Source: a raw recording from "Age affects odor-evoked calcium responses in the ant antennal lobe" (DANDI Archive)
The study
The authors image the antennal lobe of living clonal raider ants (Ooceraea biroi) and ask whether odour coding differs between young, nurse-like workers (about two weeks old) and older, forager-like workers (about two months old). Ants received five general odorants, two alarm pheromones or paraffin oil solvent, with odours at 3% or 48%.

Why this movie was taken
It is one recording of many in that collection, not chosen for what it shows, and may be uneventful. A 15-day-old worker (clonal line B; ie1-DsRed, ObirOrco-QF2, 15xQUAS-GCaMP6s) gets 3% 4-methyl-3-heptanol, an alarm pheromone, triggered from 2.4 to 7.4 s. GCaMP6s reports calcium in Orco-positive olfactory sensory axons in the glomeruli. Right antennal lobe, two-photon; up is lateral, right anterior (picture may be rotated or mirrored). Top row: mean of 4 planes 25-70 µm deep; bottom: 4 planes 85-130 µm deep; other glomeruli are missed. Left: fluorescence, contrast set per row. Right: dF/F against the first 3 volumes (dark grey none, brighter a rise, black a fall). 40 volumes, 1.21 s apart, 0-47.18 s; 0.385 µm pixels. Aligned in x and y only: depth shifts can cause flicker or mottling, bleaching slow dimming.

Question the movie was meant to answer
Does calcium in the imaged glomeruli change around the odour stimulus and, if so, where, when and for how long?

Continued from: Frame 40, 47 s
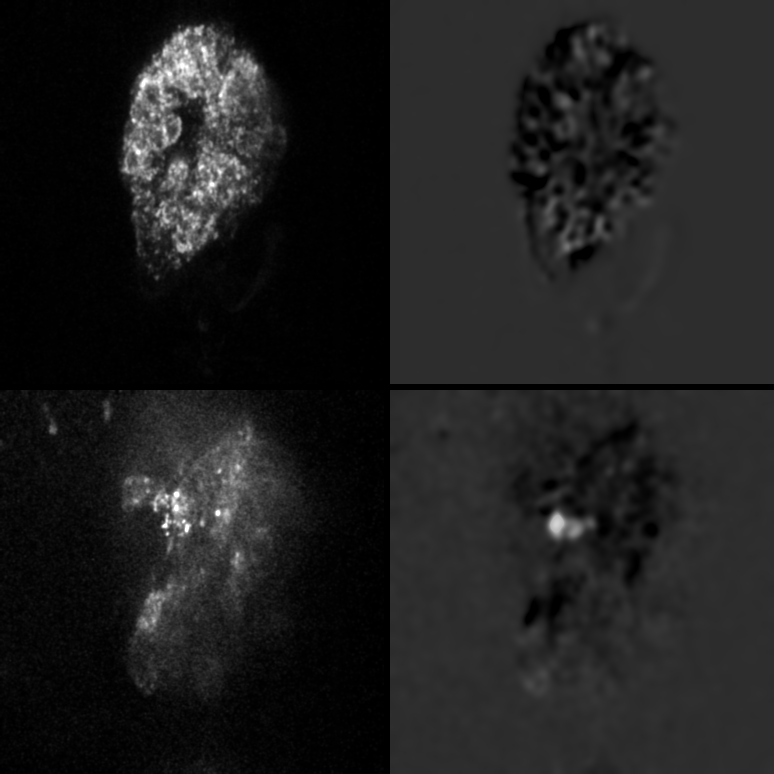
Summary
Olfactory sensory axons carry odour information from the antenna into the antennal lobe. In insects generally, axons sharing a receptor converge on one glomerulus, so GCaMP6s in these Orco-positive axons reports the lobe's sensory input. At 0-2 s the axons were at rest. About two seconds after the 2.4 s trigger the lobe shifted abruptly in depth, blurring shallow glomerular rims and placing gains beside losses. It held this position to about 12 s, then returned unevenly, with shallow rims crisp again by 23 s. Separately, one glomerulus at the medial edge of the deep planes, flat at 6 s, brightened from 7-8 s and stayed at about double its resting fluorescence from 12 to 18 s. It was still about 55% above rest at 28 s, fell to about 20% by 35-41 s and reached rest by 44-46 s. Small movements continued, and a jolt at 47 s closely repeated the shallow mottling of 25 s and brightened the central deep spot beyond its earlier level, but left this glomerulus at rest. Mild shallow dimming probably includes some bleaching.

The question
Probably yes, in at least one glomerulus. The medial deep glomerulus (about 15 by 9 µm) rose about 4-5 s after the trigger opened, peaked at roughly +100% around 12-18 s and took over 30 s to subside. Movement does not explain it well: it was flat when most of the displacement was complete, high when the lobe had largely returned, and unresponsive to the jolt at 47 s. It filled evenly within an outline visible at rest. In a second pheromone recording of this ant the same site rose more weakly and noisily (about +40% by 10 s), and in another young ant a glomerulus at the matching site rose to about +95% by 10 s and faded over the next 20 s. This site also brightened when this ant received 3-hexanone, so the response may not be specific to the alarm pheromone. The largest fluorescence change, the mosaic and central band from 5-6 s, is best explained by movement. Other glomeruli could be masked by it or lie outside these planes, and a paraffin oil recording was not compared.

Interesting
1. The lobe's first shift came about two seconds after the trigger and before the medial glomerulus rose. This ant's lobe also moved at about 6-7 s in its second pheromone recording and in its 3-hexanone recording, so the stimulus, airflow or arousal may provoke movement without needing an alarm pheromone. Spontaneous jolts also occur; confidence in any odour link is low to moderate. Film the antennae and body during pheromone and paraffin oil trials.

2. The medial glomerulus's signal outlasted the trigger by more than 20 s. Lingering odour, slowly adapting receptors or slow calcium clearance could each do this. I am fairly confident of a calcium rise but not of its cause. Measure odour at the antenna, test graded concentrations, and repeat with denser depth sampling and a calcium-insensitive co-label.

3. Several shallow glomeruli have bright rims around dim cores, reappearing whenever the lobe returns. Sensory terminals may concentrate at the periphery, leaving cores to projection neurons or interneurons. I am confident of the pattern but only moderately of its cause, since uneven reporter expression could contribute. The medial glomerulus brightened throughout, so not all share this layout. Co-stain sensory axons, synapses and projection neurons in fixed brains.

